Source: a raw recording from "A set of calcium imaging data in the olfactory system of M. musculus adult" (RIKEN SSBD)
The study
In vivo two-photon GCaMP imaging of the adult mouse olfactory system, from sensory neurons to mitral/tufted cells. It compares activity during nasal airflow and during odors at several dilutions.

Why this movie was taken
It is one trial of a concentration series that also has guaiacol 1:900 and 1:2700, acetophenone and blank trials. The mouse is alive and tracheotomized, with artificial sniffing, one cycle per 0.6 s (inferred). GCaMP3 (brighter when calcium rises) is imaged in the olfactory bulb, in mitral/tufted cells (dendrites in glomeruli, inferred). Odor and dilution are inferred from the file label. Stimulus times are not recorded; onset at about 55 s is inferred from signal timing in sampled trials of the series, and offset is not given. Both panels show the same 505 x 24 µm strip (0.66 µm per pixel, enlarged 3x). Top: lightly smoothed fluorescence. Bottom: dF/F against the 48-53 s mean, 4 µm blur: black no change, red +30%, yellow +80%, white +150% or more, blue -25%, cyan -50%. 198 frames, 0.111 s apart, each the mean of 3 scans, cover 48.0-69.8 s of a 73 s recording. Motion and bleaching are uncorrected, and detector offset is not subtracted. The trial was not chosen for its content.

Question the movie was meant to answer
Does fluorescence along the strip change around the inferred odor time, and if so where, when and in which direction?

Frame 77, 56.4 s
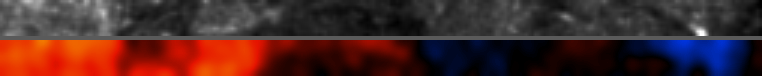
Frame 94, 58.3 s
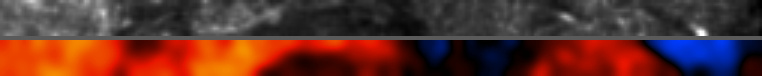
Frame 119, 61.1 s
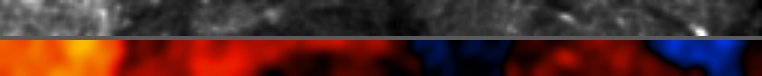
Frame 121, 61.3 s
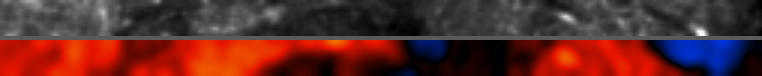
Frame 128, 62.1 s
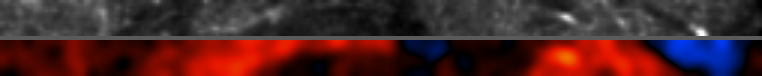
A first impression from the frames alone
Odor creates a sniff-phase lead that scales with dose and shrinks afterward. Before odor the territories peak almost together. During the response the first peaks about 0.2 s before the second, so at 61.3 s one falls while the others climb. Late in the recording the lead is about 0.1 s. Per the notes it is about 0.16 s and 0.12 s at weaker doses and absent without odor. Intensity-to-latency coding is established in the bulb. What merits a look is that a residual lead remains after the first glomerulus is suppressed, when strong excitatory drive can no longer explain it. Inference: part of the lead may come from delay of the neighbours, or from earlier inhibition truncating the first glomerulus's input.

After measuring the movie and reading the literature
Odor pulls neighboring smell units apart in time
In one mouse breathing to a machine, guaiacol made one smell-processing unit peak earlier in each sniff and two neighbors peak later, and at the strongest dose the neighbors stayed late after the early unit had returned to its normal timing.

What cannot be tested comes first: there is one mouse and one trial per dose, doses apparently run from strong to weak, and there is no airflow or valve record. Cause is therefore open.

All territories pulse with the artificial sniff. Before odor T1 and T2 peak within about 20 ms of each other, with T3 up to about 40 ms behind T1. The first reader's lag is real. During guaiacol T2 trails T1 by 176-214, 148-166 and 112-123 ms from strong to weak dose, against at most 22 ms in the blank and 13 +/- 9 ms in 37 odor-free windows. By the last window only 1:300 (75 ms) is clearly outside that range. Scan delay runs down the strip, not along it, and frame averaging is common to all territories.

Which side moves? The sniff machine is a clock. In the odor period T1 shifts earlier by 94, 71 and 48 ms, while T2 shifts later by 94, 68 and 67 ms and T3 by 94, 80 and 43 ms; blank shifts are +2, +3 and +13 ms. The directions hold in 9 of 9 territory-dose pairs and at five clock frequencies. Stronger-is-earlier describes T1 only.

At 1:300 the late residual lies mainly in the neighbors: T1 is at -2 ms, T2 at +76 and T3 at +67. This survives a change of clock frequency for T2. At the weaker doses the late split depends on the assumed frequency and is not secure. Just after offset T1 at 1:300 is still 45 ms early, so it shares the first seconds of the residual. The first reader's guess that neighbors are delayed is supported; truncation of T1 is not supported for the late period, and may contribute during odor.

Why does the lag scale with dose? An odor component of fixed timing added to the airflow rhythm predicts the step up from 1:2700 in T1 and T3, but not the step from 1:900 to 1:300 in any territory, and no dose trend in T2. It is a partial account. Additive paths beat pure rotation in 8 of 9 cases, with one extra parameter. Indicator saturation could add up to about 20 ms of delay in a toy model, but blank T2 brightened 36% without shifting.

The delay tracks brightness in only 2 of 6 neighbor-dose pairs. Lingering odor is not excluded. Acetophenone makes T3 lead instead, so timing depends on odor as well as on glomerulus.

The nearest opened paper reports graded phase advance of putative mitral cells. Odor-evoked phase shift of an airflow rhythm is the claim of the probable source, known only second-hand. What is left is the two-sided shift and, in one trial, a delay that outlasts it; both may be in the unread source.

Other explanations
1. Intensity-to-latency coding. For: T1 advances with dose, and its added component advances about 25-30 ms more at 1:300. Against: T2 and T3 are excited yet shift later in 6 of 6 neighbor-dose pairs. Probability as sole account 0.15; as a contribution in T1 0.5.

2. Inhibition truncating T1 (first reader). For: at 1:300 T1's advance grows from -78 to -117 ms across the odor blocks as its in-phase part shrinks, and T1 is still 45 ms early just after offset. Against for the later residual: T1 is then 29% below baseline but at baseline phase (-2 ms); acetophenone-suppressed T1 (-45%) is at +19 ms. Probability as main cause of the late residual 0.1; of part of the advance during odor 0.3.

3. Ongoing lateral inhibition from active T1 delays the neighbors. For: T2's largest delays fall in the odor period. Against: at 1:300 T2 stays 67-83 ms late for 7 s after T1 falls. Slow inhibition is not excluded. Probability 0.15.

4. Indicator saturation or kinetics. A toy with symmetric drive gave no shift, but one with a brief asymmetric drive gave up to 20 ms of delay as tonic level rose. It could add to the neighbors' delay, not produce T1's advance in that toy. Blank T2 brightening without delay argues against a large effect. Probability as main cause 0.07; as a minor part 0.35.

5. Lingering odor or a changed air path sustaining T2 and T3. For: offset is not recorded; T2 is still +49% at the end of 1:300; T2 and columns 225-245 also change in the blank. Not excluded; 0.4 as the reason the delay persists.

6. Trial order: file numbers 19, 20, 21 run strong to weak, one trial each. Not excluded for the dose trend.

7. Noise, scan delay or frame averaging. Against: null windows, row gradient, common averaging. Probability 0.02 for the odor-period lag. Clock error matters for the late split at weak doses.

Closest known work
NEAREST OPENED: PMC7378796. Putative mitral cells fire earlier in the sniff, graded with evoked rate; tufted cells hardly shift. Same: T1's advance. Left over: two neighbors shifting later under the same odor, and at 1:300 that delay outlasting T1's shift.

- Iwata et al. 2017 (no PMC id found, not opened): odor-evoked phase shifts of an airflow rhythm, the likely source. It may already contain all of this.
- PMC12506969 (opened): summarizes the above; its own work is on airflow discrimination and inhibitory neurons.
- PMC4672005 (opened): mitral/tufted latency against concentration and adaptation; spikes, awake mice.
- PMC6306510 (opened): stronger odor or faster sniff shortens latency; same direction as T1, opposite to T2 and T3.
- PMC12236928 (opened): early glomeruli stable across concentration, later responses vary; no post-odor rhythm phase in the passages read.
- PMC13066794 (opened): anticorrelated ON and OFF ensembles with persistent post-odor activity; no sniff-phase analysis in the passages read.
- PMC6597857 (opened): diverse inhalation-linked latencies in mitral/tufted cells.
- PMC3610170 (opened): sniff-locked glomerular signals; no matching phase result in the passages read.

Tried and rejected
- My first claim that additive mixing explains most of the dose scaling: narrowed after the leave-one-dose-out test.
- My claim that the neighbors' delay fades with brightness: correlation of brightness with shift is 0.88 and 0.84 for T2 at 1:900 and 1:2700, but 0.18 at 1:300, and -0.29, -0.08, 0.02 for T3. Holds in 2 of 6 pairs; dropped as general.
- My claim that saturation cannot shift phase: true only for symmetric drive; the asymmetric toy gives up to 20 ms.
- Per-movie frequency gave 1.6635-1.6675 Hz and a spurious drift; replaced by the blank's 1.6668 Hz. Late shifts move about 13 ms per 0.0014 Hz.
- Post-odor "added" phasors for T1 sit near half a cycle: the rhythm shrank; not read as timing.
- Columns 95-130 are too dim for stable phase. Columns 225-245 dim about 22% in the blank too, so their fall is not odor-specific.
- Folded waveforms do not separate onset from peak at 111 ms.
- Deconvolution not run: kinetics unmeasured, and one shared linear filter cannot change a lag. Unequal kinetics remain untested.

